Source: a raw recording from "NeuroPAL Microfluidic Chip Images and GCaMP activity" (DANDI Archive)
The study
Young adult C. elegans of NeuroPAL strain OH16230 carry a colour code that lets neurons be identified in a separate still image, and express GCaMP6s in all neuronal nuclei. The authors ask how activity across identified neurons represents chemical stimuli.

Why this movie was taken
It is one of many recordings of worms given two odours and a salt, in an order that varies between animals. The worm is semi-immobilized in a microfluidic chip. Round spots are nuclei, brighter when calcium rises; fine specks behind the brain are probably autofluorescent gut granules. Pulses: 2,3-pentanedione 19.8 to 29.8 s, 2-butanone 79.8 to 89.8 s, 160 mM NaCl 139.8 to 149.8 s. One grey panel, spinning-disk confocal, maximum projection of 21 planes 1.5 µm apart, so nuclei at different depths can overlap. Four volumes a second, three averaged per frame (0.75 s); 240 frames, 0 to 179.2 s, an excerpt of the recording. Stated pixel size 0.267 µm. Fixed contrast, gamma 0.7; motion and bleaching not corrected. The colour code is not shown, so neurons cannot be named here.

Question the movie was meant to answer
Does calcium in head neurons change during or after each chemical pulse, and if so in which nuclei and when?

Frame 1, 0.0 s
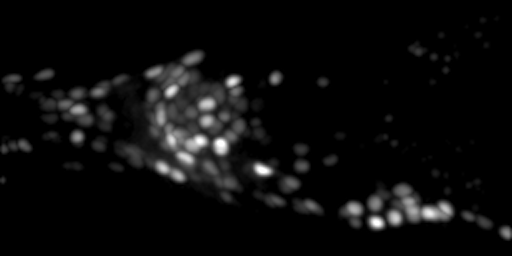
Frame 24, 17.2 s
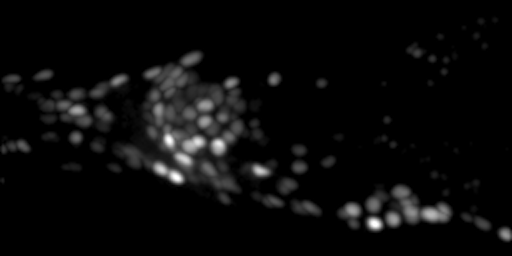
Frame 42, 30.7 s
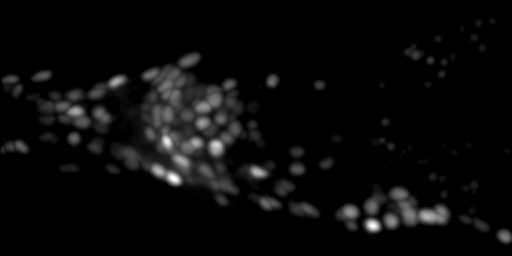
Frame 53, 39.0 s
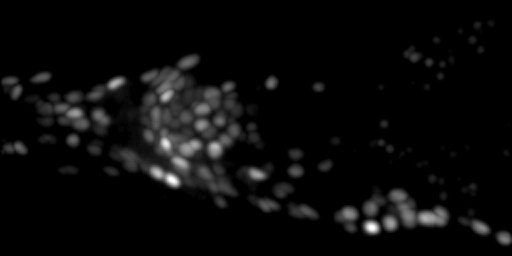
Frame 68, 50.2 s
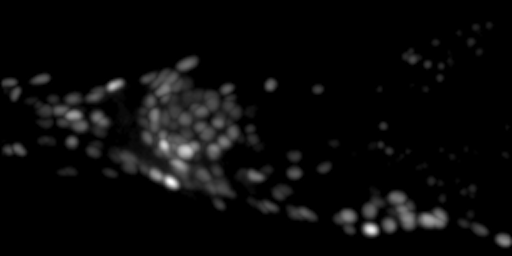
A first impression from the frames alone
The opening seconds resemble the entry into the same network state near 141-146 s: the front cell of the ventral pair leads and the rear cell lags. Seen: at 0 s the front member is brighter than the rear, and the rear overtakes it by about 10 s. When the group returns at 143-146 s the front is again brighter, and the rear has nearly caught up by 158 s. The rear also outlasts the front after the 49-54 s collapse. In both periods the dorsal neuron behind the ring is bright and the lateral ring-edge neuron is fading. Inference: the movie probably starts just after a state switch, and the pair's brightness ratio tracks time since entry. This would make entry stereotyped and partly independent of salt.

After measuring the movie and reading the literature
Slow nucleus trails its fast neighbour, once seen
In one worm, one of two neighbouring ventral head nuclei rose and fell more slowly than the other in the one switch-on and two switch-offs recorded, but both began to rise in the same frame and their brightness ratio does not tell how long ago the switch happened.

Two claims fail or stay untested, so they come first. The brightness ratio of the ventral pair is not a clock of time since entry, and the claim that the movie opens just after a state switch cannot be decided, because frames before 0 s, which exist in the raw file, are outside this excerpt.

What is seen: in this one worm, two adjacent ventral nuclei join and leave the same active group. The rear is slower in 1 of 1 recorded entries (half-rise 143.0 v 141.5 s) and 2 of 2 collapses (half-falls 13.5 v 2.25 s and 6.75 v 1.5 s). In the opening the front starts brighter and the rear passes it at about 6-7 s. Both members begin to rise at 139.5 s, so the front does not demonstrably start first. The cause of the slowness, in firing, synapses or calcium handling, is untested.

The opening resembles the later entry somewhat: frames at 0-3 s best match 142.5 s and frames at 9-15 s match 157.5 s or later. But the preference at 0 s is within bootstrap error, and individual nuclei disagree: one that brightens for 9 s after the later entry fades in the opening. The dorsal and ring-edge neurons also light up near 117 s without any entry. The ratio is 0.84 at 0 s and 1.5 by 15 s, but 0.24-0.5 through 2-13 s of the later episode; unclipped flanks agree. One linear filter does not fit both episodes.

The return may have begun before salt: 6 of 19 rising nuclei cross threshold before 139.0 s and 11 of 19 by 139.5 s, against a nominal 139.8 s pulse. This is one event with unverified valve timing.

Across the other movies the stated order repeats in 0 of 5. A similar pair in rec_16006554 lags by 3 s in 2 of 2 episodes with the rear leading. Lagged neighbours are common: 14 of 75 adjacent pairs here, 22 of 291 elsewhere, only 6 of those 22 front-fast.

Could processing have made it? Projection could hide a nucleus beneath the rear one. Averaging three volumes limits onset order to 0.75 s. Clipping flattens the rear plateau from about 12 to 48 s, and the crossing time depends on the ROI. Excerpting removes the very moment the inference needs. None readily explains slow rear kinetics at both episodes.

PMC7014571, opened, already describes slow risers within command states; PMC6624016, opened, reports onset patterns consistent within but not across animals. What remains new is one unnamed pair. This is ordinary state-group kinetics.

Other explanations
1. Mid-state dip and recovery before 0 s instead of an entry: about 0.45, not excluded; untestable in this excerpt.
2. Light-on, bleaching or focus settling: the recording was already about 40 s old. Opening change is ordinary in main (0.17 of nuclei, rank 14 of 55 windows) though prominent in rec_16006543 (0.33, rank 4 of 55). It may add to declines, but does not predict one nucleus rising beside falling ones. About 0.05 for the pair.
3. Overlap in the maximum projection: flank ROIs keep the slow rear rise and decay, and the nuclei look separate. A hidden nucleus at another depth under the rear one is not excluded. About 0.08.
4. Display clipping: flattens the rear plateau; does not cause the slow rise. About 0.03.
5. Indicator or nuclear calcium handling rather than neural lag: compatible with the best explanation, untested.
6. Chance: adjacent lagged pairs are common (36 of 366 in six movies at my threshold), so finding one is not special.
7. Salt triggered the return: about 0.35; disfavoured by threshold crossings before the nominal pulse, one event, commanded times only.

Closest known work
Nearest: PMC7014571 (opened, passages). Same: immobilized whole-brain imaging, global command states, and some motor neurons with 'slow rises following AVA fall and activity plateaus throughout forward command states'. Differs: named neurons, no ventral pair comparison. Left as new: only this unnamed pair's measured kinetics.
PMC6624016 (opened, passages): onset activity is stereotyped within an animal but does not decode across animals. It fits rec_16006554's within-animal repeat and the opposite order between worms. Differs: no pair.
PMC13246447 (opened, passages): stereotyped order during turns, moving animals.
PMC13277833 (opened, passages): integrator neurons outlasting aversive input by seconds to minutes.
PMC13661047 (opened, passages): NeuroPAL-GCaMP6s clusters AVA, RME, SMDD, SMDV with different speeds; bacterial stimulus.
PMC8570696 (opened, passages): RIM and global states; background.

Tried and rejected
One fixed low-pass filter from front to rear: the fit to 0-105 s overpredicts the second episode (peak 24.6 v 13.0; gain 1.0 v 0.48, rise tau 3 v 11.5 s). Exponential fit to the first rear decay gave tau 31 s with a negative offset, so not used as a constant. Derivative matching: unspecific. Dropping the pair left the opening match unchanged. Latency table in other movies: too heterogeneous to match cells; the apparent slow decayer in rec_16006538 fluctuates independently. In rec_16006554 the lagging member clearly outlasts in 1 of 2 episodes; in the second both half-falls were 120.0 s. The earlier version of this report said the flank ROI confirmed the crossing; it confirms the slow rise only.

